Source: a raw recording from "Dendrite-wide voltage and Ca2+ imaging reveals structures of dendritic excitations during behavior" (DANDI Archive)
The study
The authors image voltage and calcium simultaneously across the dendritic trees of mouse hippocampal neurons during behaviour, through an implanted prism that gives a side view. Neurons express virally delivered Voltron2 (voltage, loaded with JF608 dye) and GCaMP8m (calcium).

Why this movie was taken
It is one recording of a collection made to study how electrical excitations and calcium signals are organised across dendrites; it was not chosen for what it shows. Mouse C010 (male C57BL/6J, 112 days), area CA2; dendrites of one or a few labelled neurons, with cell bodies where in view. Only GCaMP8m is shown (488 nm, spinning-disk one-photon; brighter as calcium rises); the 1 kHz voltage channel is not. Top: fluorescence, fixed contrast. Bottom: dF/F of the same field against each pixel's 30th percentile in this clip, -1% (black) to +16% (white), slow fading divided out; leftover motion can outline edges and specks. 200 frames, 0 to 57.52 s, about 0.29 s apart, each averaging 12 raw frames (about 41.5 Hz), so faster events are blurred. It is an excerpt, rigidly motion-corrected. The scale is not recorded; the picture may be rotated or mirrored. No usable behaviour or reward times exist, and no stimulus is stated.

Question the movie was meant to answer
Does calcium change in the labelled neurons during this period, and if so, when, where and over what extent?

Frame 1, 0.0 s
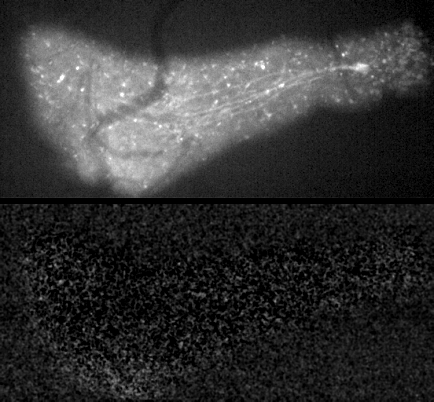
The labelled cell is probably a CA2 pyramidal neuron seen side-on through the prism: a bright, compact cell body gives rise to a bundle of thin processes, most likely apical dendrites, that diverges through the neuropil. A darker band crossing the tissue is probably a blood vessel absorbing light, and the scattered bright puncta could be other labelled processes or autofluorescent deposits.

In pyramidal neurons generally, synaptic input depolarises the dendrites, and spikes started near the soma can travel back into them. Voltage-gated calcium channels and NMDA receptors then admit calcium, which pumps and buffers clear over tenths of a second or longer. GCaMP8m reports that calcium rather than voltage, so a single spike may leave little trace here, whereas bursts or dendritic plateau potentials should leave more. The recording tests whether such calcium rises occur, and whether they fill the whole tree or stay within single branches.

For now the neuron appears to be near its resting calcium level: GCaMP8m's baseline glow outlines soma and dendrites, but dF/F traces neither. The weak patches among the grain, and the faint haze at the tissue edge farthest from the soma, do not follow a branch and are more likely noise or background drift than local calcium entry.

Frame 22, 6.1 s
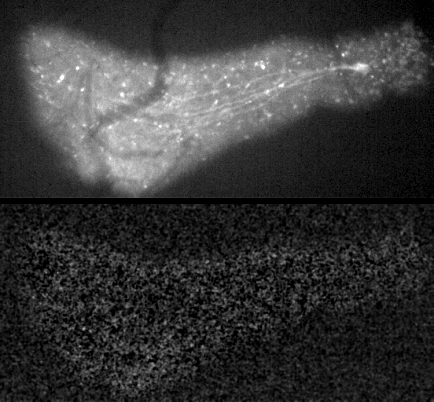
The neuron stays calcium-quiet through these six seconds: GCaMP8m dF/F never traces the soma or the diverging dendrites, so neither a tree-wide rise nor a rise confined to one branch is detectable. The cell may still be receiving subthreshold input or firing isolated spikes, because the calcium these admit could be too small or too brief to stand out after averaging. Sustained bursts or large dendritic plateaus are less likely, since their calcium would probably outlast a single frame.

A small vessel beyond the main one probably absorbs less light for a moment: a thin streak lights up along its narrow dark band at 2.3 s and again at 5.5 s, for one frame each time. A passing change in its blood content, or a slight displacement, could expose more background glow; calcium in a process running beside it is less likely but not excluded.

The surrounding neuropil carries a faint haze, strongest toward the far dendritic end, that spreads more evenly across the tissue by 6.1 s. Weak activity in many out-of-focus processes could produce this, but so could slow changes in blood absorption, focus or the fitted baseline. A faint patch along the tissue margin near the soma, seen on and off from about 4 to 6 s, follows no dendrite and is probably residual motion.

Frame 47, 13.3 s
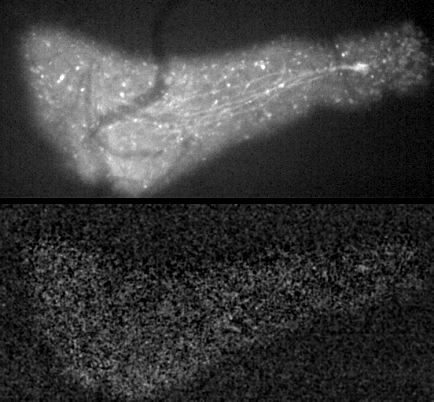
A short stretch of process among the dendrites probably admits calcium on its own while the soma stays quiet. At 11.5 and 11.8 s GCaMP8m dF/F lights one compact, slightly elongated spot beside the lowermost daughter dendrite, about 7% above its surroundings; it has mostly faded by 12.1 s. No permanently bright speck sits there and the tissue barely moves then, so displacement is an unlikely cause. A cluster of active synapses, a local dendritic spike or a piece of another labelled cell's axon or dendrite could do this, and a drifting fluorescent particle cannot be excluded.

The soma itself may admit a little calcium, but the evidence is weak. A thin streak runs along the cell body and the start of its main dendrite at 9.8 to 10.1 s, a slightly stronger signal appears at 12.1 s and a small somatic spot at 13.3 s. A few spikes could produce such small rises, but the streaks are narrower than the soma and coincide with one tissue margin darkening, as expected when a bright cell shifts slightly. The 13.3 s spot, with calmer margins, barely exceeds the grain.

No tree-wide event is detectable, and the diffuse neuropil haze persists without following any process.

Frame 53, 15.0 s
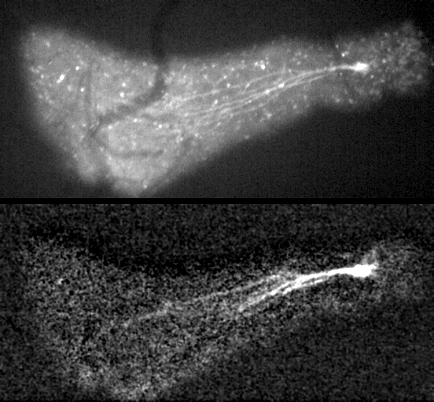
The neuron now takes up calcium strongly through its soma and proximal apical dendrites, the first unmistakable event. At 14.7 s GCaMP8m dF/F barely marks the soma; one frame later, at 15.0 s, it saturates the display there and traces the main dendrite into several daughter branches, along with a short process beside the soma that may be a basal dendrite. Somatic raw fluorescence rises by about 18%, and the signal fades with distance.

A burst of spikes, or a complex spike, travelling back from the soma and opening voltage-gated calcium channels would probably produce this pattern. The weak distal signal could reflect failing backpropagation, but also thin branches diluted by background fluorescence.

A process beside the main vessel lights up before the soma does. Its streak is already about 3% above its surroundings at 14.7 s, is about as bright at 15.0 s and is mostly gone at 15.3 s, whereas the daughter dendrite between it and the soma rises clearly only at 15.0 s. The larger tissue shift at 14.5 s did not produce it, so local calcium is likelier than motion. It may belong to another labelled neuron, or be a distal branch of this one excited first; the movie does not join it securely to either. The earlier faint somatic signals now look more like motion.

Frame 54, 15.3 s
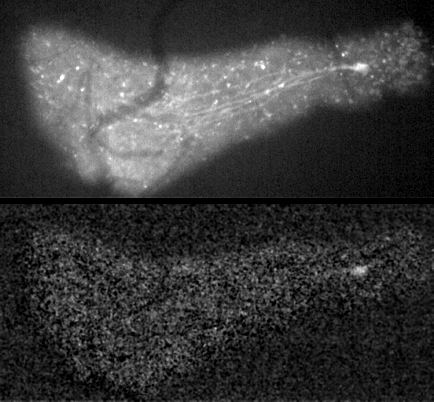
The neuron clears most of its calcium almost as quickly as it took it up. By 15.3 s GCaMP8m dF/F no longer traces the main dendrite, its daughter branches or the short process beside the soma, and only a modest glow remains in the cell body. Calcium entry therefore probably ended within or soon after the previous frame, which favours a brief burst or complex spike over a plateau sustained across several frames.

Thin dendrites generally extrude calcium faster than somata because they have more membrane per volume, which could explain the lingering somatic signal. A larger starting rise there could do the same, and display saturation at 15.0 s prevents comparing decay rates.

The tissue margin that was dark at 15.0 s has also recovered, so the tissue was displaced during the event. Movement or refocusing may have exaggerated the signal, but the selective brightening of soma and connected branches, without similar brightening of nearby puncta, still favours real calcium entry.

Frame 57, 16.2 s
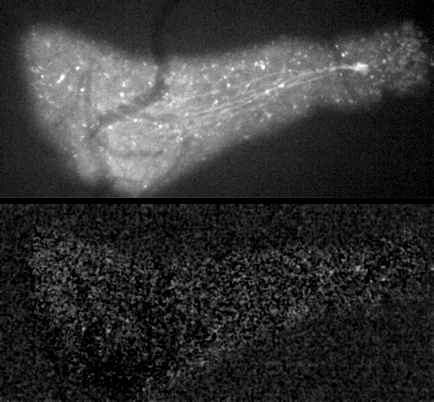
The neuron returns close to its calcium baseline within about a second of the burst-like event. The somatic GCaMP8m signal left at 15.3 s shrinks to a small spot by 15.6 s and is barely above the grain by 16.2 s, with no renewed tracing of the daughter dendrites. Pumps and buffers have probably removed most of the calcium, with little further entry. The indicator's own unbinding also shapes this decay, so it is not a direct measure of clearance.

A narrow streak along the soma and first stretch of the main dendrite at 15.9 s could be a small second calcium entry, for example from a few spikes. It is thinner than the soma, lasts one frame and is accompanied by faint parallel lines in the nearby tissue, so displacement of a bright structure is more likely.

The neuropil at the far dendritic end dims after opposite margins brighten and darken at 15.6 s. Because this follows no branch, movement, refocusing or altered blood absorption explains it better than falling dendritic calcium.

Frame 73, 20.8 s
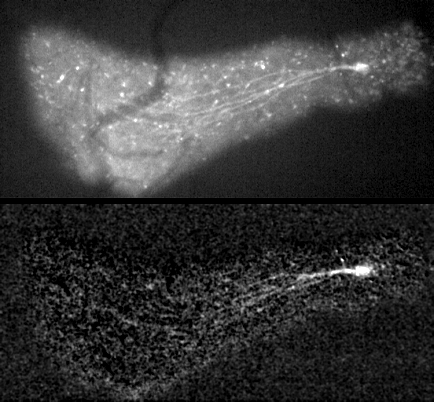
The neuron fires at least two more burst-like calcium events, so the one at 15.0 s was not isolated. At 17.1 s GCaMP8m dF/F saturates in the soma and traces the main apical dendrite into its daughters, but by 17.6 s only a small somatic spot remains. At 20.8 s the same compartments light up again, with several daughter branches resolved. Tissue margins hardly differ between 16.2, 17.1 and 17.6 s, so movement cannot easily explain the 17.1 s event. The repeated soma-weighted pattern suggests spike bursts backpropagating into the tree, although whether the soma or dendrites lead is unresolved.

At 18.2 s a different set of dendrites admits calcium while this soma stays quiet. Several connected, branched processes light up for a single frame, about 4 to 5% above their surroundings. They run obliquely from the tissue margin, cross the neuron's own branches at an angle and continue past the vessel. Raw fluorescence rises along them and the tissue does not move, so this is probably calcium entry. Their course suggests another labelled neuron whose cell body is out of view; a regenerative event limited to a few distal branches of this neuron is less likely.

From 18.5 to 19.9 s, thin streaks, persistent specks and brightened margins look like motion rather than firing. Faint streaks near the vessel at 20.8 s may be distal dendrites or displaced vessel edges.

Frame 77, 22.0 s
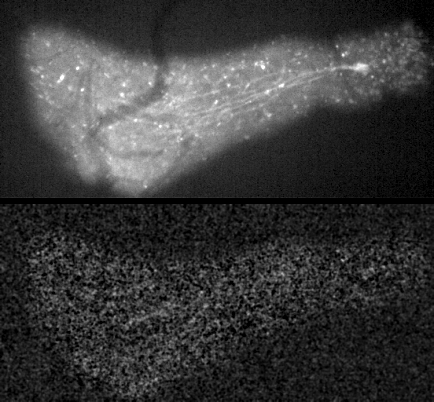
The neuron clears its third burst-like calcium load within roughly half a second, as it did after the first. By 21.1 s GCaMP8m dF/F no longer traces the daughter dendrites. Only a small somatic signal and faint fragments of the main dendrite remain, and by 21.4 s the soma has nearly merged with the grain. It stays near baseline to 22.0 s, so there is no sign of sustained entry or another burst.

Specks beside the main dendrite stay lit at 21.1 s, so the tissue was probably still displaced as the branches faded. Displacement alone therefore does not light the tree, which supports real calcium entry at 20.8 s. The streaks beyond the vessel also outlast the dendritic signal, so vessel movement or changed absorption remains the likelier cause of those.

At 22.0 s, with the soma quiet, a faint band appears beside the main vessel on the same course as the process that lit up at 14.7 to 15.0 s. It continues away from the vessel where the vessel bends, so a second, weaker calcium entry into that process is a better reading than a displaced vessel edge, though the signal is small. The neuropil haze that returns follows no branch.

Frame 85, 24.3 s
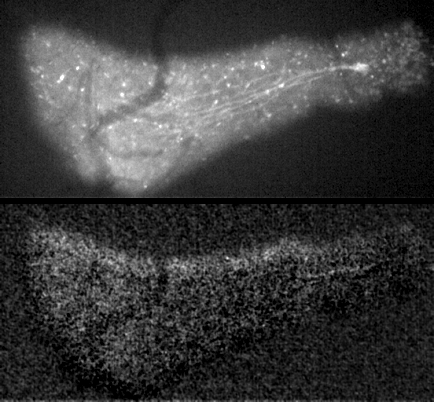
The neuron stays close to its calcium baseline, with no fourth burst-like event in the frames from 22.0 to 24.3 s. GCaMP8m dF/F neither fills the soma nor resolves the daughter dendrites. Subthreshold input or isolated spikes could still be occurring below detection.

At 24.3 s a thin streak follows the main dendrite and skirts the soma, but the tissue shifts at the same moment: one long margin brightens while the opposite one darkens. The streak is therefore probably a displaced bright dendrite, although a small calcium entry beneath it cannot be excluded. This shift also helps with the earlier events, because a clear displacement here does not make the soma and its branches light up together, as they did at 15.0, 17.1 and 20.8 s.

The band near the vessel at 22.0 s is gone by 22.3 s with the soma quiet, leaving no sign of sustained distal dendritic calcium. The brighter neuropil along the margin follows no branch and is more likely movement than population activity.

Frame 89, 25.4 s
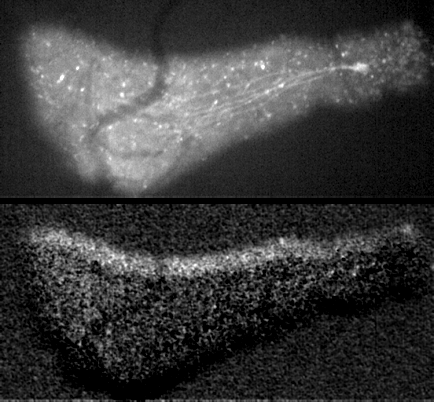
The neuron stays near its calcium baseline while the tissue around it probably moves further and holds its new position. From 24.6 to 25.4 s GCaMP8m dF/F neither fills the soma nor resolves the daughter dendrites. A short streak along the main dendrite at 25.1 s breaks into small specks by 25.4 s, so it is more likely residual motion than a few spikes, although a small calcium entry cannot be ruled out.

The neuropil along one long margin brightens further and the opposite margin stays dark for about a second. Population calcium would be unlikely to follow the border so closely with matching loss on the other side. The brain probably shifted relative to the lit or focused region, perhaps with a change in posture, but no behaviour record can test this. Such a sustained shift without a lit soma or branches again separates movement from the three burst-like events, while making weak signals harder to detect now.

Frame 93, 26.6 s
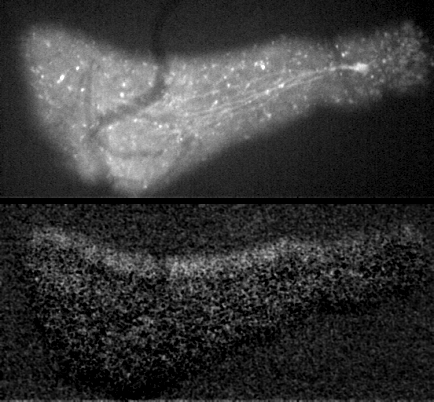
The neuron remains near its calcium baseline, now for more than five seconds since the burst-like event at 20.8 s. GCaMP8m dF/F neither fills the soma nor traces connected daughter dendrites. Specks beside the proximal main dendrite at 25.7 s and again at 26.6 s do not join into a branch, so they are more likely residual displacement than local calcium entry. Subthreshold input or sparse spikes could still go undetected, more so while the tissue is displaced.

The tissue is probably drifting back towards its earlier position: the bright margin weakens gradually through 26.6 s, and the dark opposite margin becomes shallower along the dendrites and near the soma, though it persists at the far dendritic end. Such a slow, paired relaxation at the two borders fits movement or refocusing better than neuropil calcium being cleared. A faint patch near the vessel at 26.6 s follows no dendrite and barely exceeds the grain.

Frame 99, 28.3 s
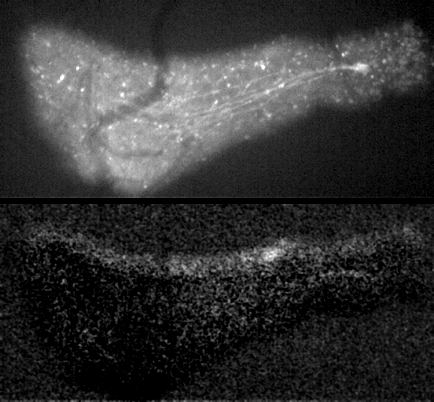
The labelled neuron stays without a burst-like event, but a separate source near the tissue margin is probably admitting calcium. A compact, blurred patch beside the middle stretch of the dendrites, clear of the visible branches, emerges in GCaMP8m dF/F at 27.5 s. It reaches about 7% above the neighbouring margin at 27.7 to 28.0 s and has dimmed by 28.3 s. A thin oblique process near it, which crosses the neuron's own dendrites, brightens weakly over the same frames, so an out-of-focus labelled cell with its dendrites is a likely source. The patch sits close to where the processes that lit up at 18.2 s reached the margin, so the same cell may be involved. Its rise and fall over about a second is slower than the neuron's earlier events.

Movement is now a weaker alternative. The tissue's drift back ended around 27.2 s and the paired margin changes then returned, with the opposite margin and the distal neuropil beyond the vessel darkening through 28.3 s. But the shift around 25.4 s was about twice as large and made no such patch, so displacement alone would not readily explain it.

A thin streak along the proximal main dendrite at 28.3 s leaves the soma unfilled and the daughters untraced, so it is probably displacement again, with a few spikes not excluded.

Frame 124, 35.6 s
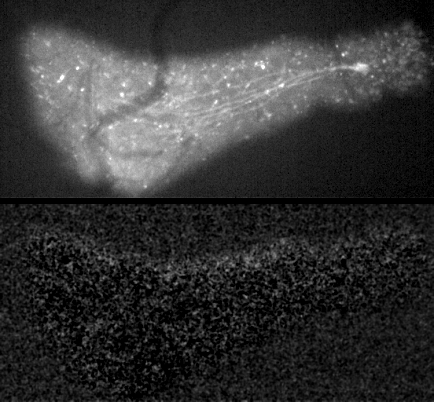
The separate source near the tissue margin flares twice more, at 30.3 and 34.1 s, while the labelled neuron stays without a burst-like event. Each time the blurred patch beside the dendrites rises about 5 to 7% above the neighbouring margin for one frame, and a thin oblique process crossing the neuron's dendrites lights up with it in GCaMP8m dF/F. Tissue displacement is small at 30.3 s, and the larger shift at 33.2 s, when one whole margin brightens and the opposite one darkens, lights neither the patch nor the process clearly. Brief calcium entry into an out-of-focus labelled cell and its dendrites therefore explains both flares better than movement. The patch is weak or absent between them, so these look like separate events rather than one slow rise.

The labelled neuron's soma never fills and its connected daughter dendrites are never traced from 28.3 to 35.6 s. Its silence during both flares means the two cells are not firing bursts together here, though subthreshold input or sparse spikes could go undetected. Faint specks along the proximal main dendrite at 34.4 s leave the daughters untraced and are more likely displacement than a few spikes.

The tissue settles by 31.8 s, shifts again around 33.2 s and largely relaxes by 35.6 s.

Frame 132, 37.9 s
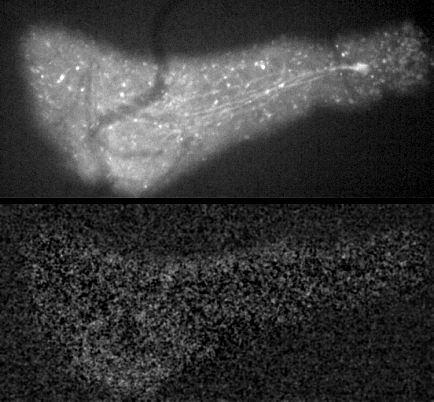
The labelled neuron stays near its calcium baseline: GCaMP8m dF/F neither fills the soma nor traces connected daughter dendrites from 35.6 to 37.9 s. These moments are close enough that another large burst would probably have left at least a somatic remnant, though subthreshold input or a few spikes could pass undetected. A faint streak along the vessel at 35.8 to 36.4 s occurs with the soma quiet, so vessel displacement or altered absorption explains it better than distal dendritic calcium.

The neuropil beyond the dendrites' far end brightens gradually from about 36.7 to 37.9 s without outlining a branch. This haze begins while the tissue margin is still bright, and the margin fades only by 37.6 to 37.9 s, so recovery from one simple sideways shift does not fully explain it. Refocusing or a fall in local blood absorption is plausible, as is weak calcium in many out-of-focus processes; the movie cannot separate these.

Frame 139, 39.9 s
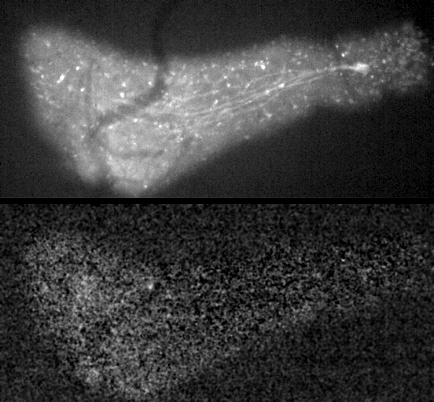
The labelled neuron stays near its calcium baseline, while the neuropil beyond the vessel brightens broadly. GCaMP8m dF/F shows a thin streak along the first stretch of the main dendrite at 39.6 s, but the soma does not fill, the daughters stay dark and the streak is gone by 39.9 s. A few spikes could do this, though displacement of the bright dendrite is more likely.

The distal haze first stays near the tissue tip, while faint arcs at 38.2 to 38.4 s follow the curved vessel border, as expected if the vessel shifts or changes calibre. By 39.9 s the haze covers most of the tissue past the vessel and tapers toward the dendrites. Some dendrites also look slightly crisper in raw fluorescence, so a change of focus or tilt is the likeliest cause, with reduced blood absorption or weak calcium in many out-of-focus processes still possible. The spot beside the vessel at 39.6 to 39.9 s coincides with a permanently bright speck, which favours movement over local calcium entry.

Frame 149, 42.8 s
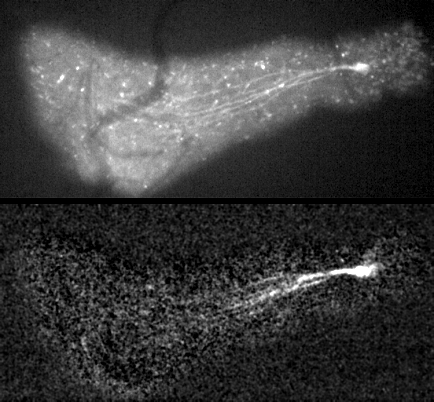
The neuron fires a fourth burst-like calcium event, the first detected since 20.8 s. GCaMP8m dF/F shows the soma and dendrites near baseline at 42.2 s. By 42.8 s it saturates in the soma and main apical dendrite and traces several daughter branches, fading before the vessel. Even raw fluorescence rises along these processes. Weaker signal around the soma's opposite side may include basal dendrites. Neighbouring puncta do not brighten similarly, so movement cannot explain this pattern. Backpropagating spikes opening voltage-gated channels remain the likeliest cause, but the rise is too fast here to show whether soma or dendrites led.

Before this, lines and an arc beyond the vessel, from 40.5 to 41.3 s, follow narrow dark bands that are probably smaller vessels, so changing calibre or displacement explains them better than dendritic calcium. The distal neuropil haze fades by 42.2 s, before the burst is seen, and thus does not track the neuron's calcium.

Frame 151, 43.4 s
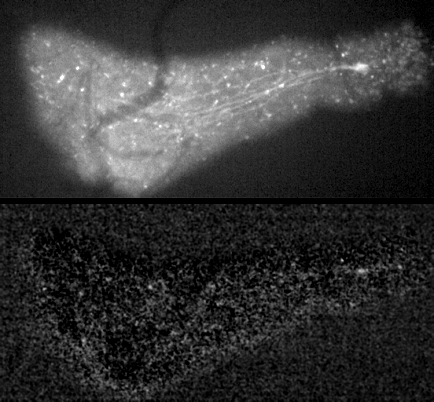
The neuron clears its fourth calcium load within about 0.6 s, much as after the earlier bursts, so it probably did not enter a sustained plateau. By 43.1 s GCaMP8m dF/F has faded from the daughter dendrites and the possible basal processes. The soma is still bright, with broken signal along the first stretch of the main dendrite, and by 43.4 s only a small somatic spot remains. The dendrite-before-soma order again fits faster extrusion from thin processes, but a smaller starting rise that sinks into the grain sooner would look the same.

The somatic remnant at 43.1 s looks stronger than the one at a similar interval after the first burst. This could mean more spikes and a larger load, or just a burst falling later within its frame.

A speck beside the main dendrite stays lit throughout, and the tissue margins and distal neuropil show a mild shift by 43.4 s. Since neither follows the neuron's decay, movement probably explains both, and it could slightly distort the last somatic signal.

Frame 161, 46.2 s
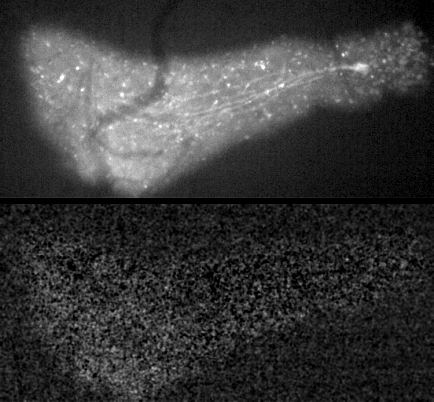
The neuron finishes clearing its fourth calcium load and returns to baseline: the somatic GCaMP8m remnant seen at 43.4 s is no longer distinct by 43.9 s, within about 1.1 s of the burst being seen. The soma does not refill through 46.2 s and no connected daughter dendrites light up, so another large burst is unlikely, though sparse spikes could go undetected.

The distal neuropil instead swings from below its usual level, darkest at about 43.9 to 44.2 s, to a broad haze by 46.2 s. A band along the vessel border appears at 44.8 s, narrows by 45.4 s and has mostly faded at 45.7 s, so the vessel probably shifted or changed calibre as the haze began to rise. Slow refocusing or changed blood absorption therefore explains the haze better than dendritic calcium, although weak activity in many out-of-focus processes remains possible. A similar haze came before the burst at 42.8 s and this one comes after it, with the soma quiet each time, so the two signals again look independent.

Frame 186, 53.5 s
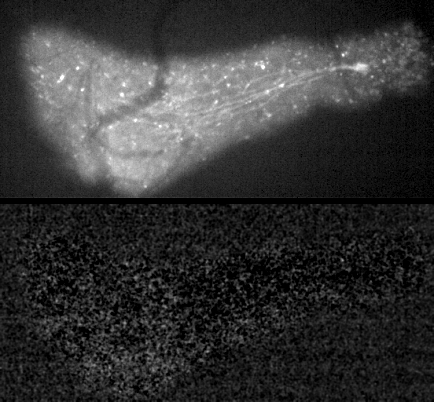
The labelled neuron shows no burst-like calcium event from 46.2 to 53.5 s: GCaMP8m dF/F neither fills the soma nor traces connected daughter dendrites in any frame. An event as large as the earlier ones would have stood out, though subthreshold input or sparse spikes could pass undetected.

A small vessel beyond the main one probably absorbs less light for a moment. At 47.4 s a forked streak lights up along a narrow dark band in the distal neuropil and is gone one frame later, when a short streak lies instead along another narrow dark band nearer the tissue tip. The first band also lit up at 2.3, 5.5, 13.9 and around 41 s, each time for a few frames at most and with the soma quiet. Narrowing, displacement or a passing change in blood content could each expose more background fluorescence. Calcium in a separate process beside the vessel cannot be excluded, but the repeated match to the dark band makes it less likely.

The distal haze is strongest around 47.4 to 48.6 s and gradually weakens by 53.5 s. It outlines no branch and the soma stays quiet, so slow refocusing or altered blood absorption remains the likelier cause, with diffuse neuropil activity still possible.

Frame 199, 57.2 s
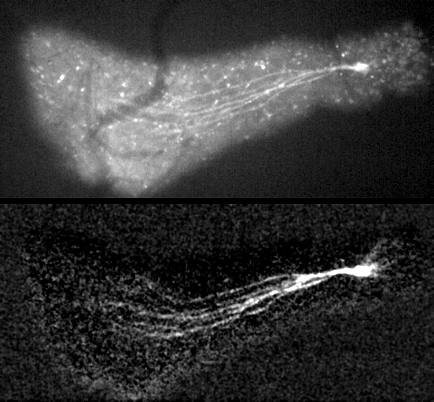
The neuron fires a fifth burst-like calcium event, and this one builds over at least two frames instead of appearing all at once. GCaMP8m dF/F leaves soma and dendrites untraced through 56.7 s. At 56.9 s the soma and main dendrite light up moderately, with only faint hints of signal in the far branches near the vessel. By 57.2 s they saturate, at least four daughter branches light up continuously as far as the vessel region, and a faint fan on the soma's opposite side probably marks basal dendrites.

The dendrites gain more than the soma compared with the first burst. Somatic raw fluorescence rises about 17%, much as at 15.0 s, but the middle and distal branches rise clearly more than they did then. Backpropagating spikes may be invading the tree better, or dendritic calcium or NMDA spikes may be adding to entry; a longer burst or complex spike would also load more of the arbor. The soma is brightest at onset, but thin branches are harder to detect, so the initiation site remains unresolved.

The tissue was already shifting at 56.7 s, with paired margin changes but no lit branches, so displacement does not explain the event. Faint streaks around the vessel could be distal dendrites or displaced vessel edges.

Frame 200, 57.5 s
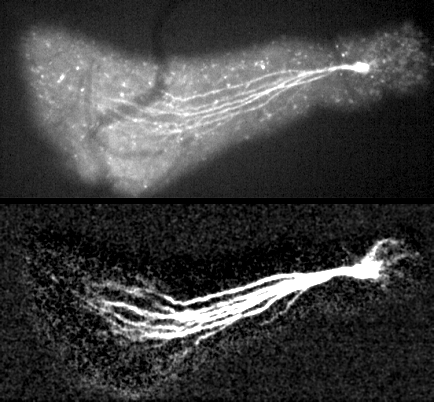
The neuron's fifth event is still growing, and its calcium now fills almost the whole visible arbor, far beyond any earlier burst. From 57.2 to 57.5 s GCaMP8m dF/F saturates along the diverging apical daughters, reaches branches past the vessel, and reveals a thin oblique side branch and curved basal dendrites. Raw fluorescence, which shows these branches crossing the vessel region, rises from about 17% to at least 50% above baseline in the soma and from about 3% to 13% in the branches near and past the vessel. Tissue margins barely change and neighbouring puncta do not brighten similarly, so this is calcium entry. The arbor, with one short trunk splitting into several long branches, matches CA2 pyramidal neurons (PMC4270080).

The frame at 57.2 s therefore caught the rise rather than the peak, and the faint streaks near the vessel then were probably distal dendrites. Earlier bursts were fading by the next frame, whereas this one has climbed through three frames, since 56.9 s. Such build-up favours sustained or intensifying entry, as in a prolonged complex spike or plateau with dendritic calcium channels and perhaps NMDA receptors adding to backpropagating spikes; a long or accelerating spike train could look similar. Signal still weakens at the distal tips, but the display saturates and the clip ends here, leaving peak, duration and initiation site unknown.

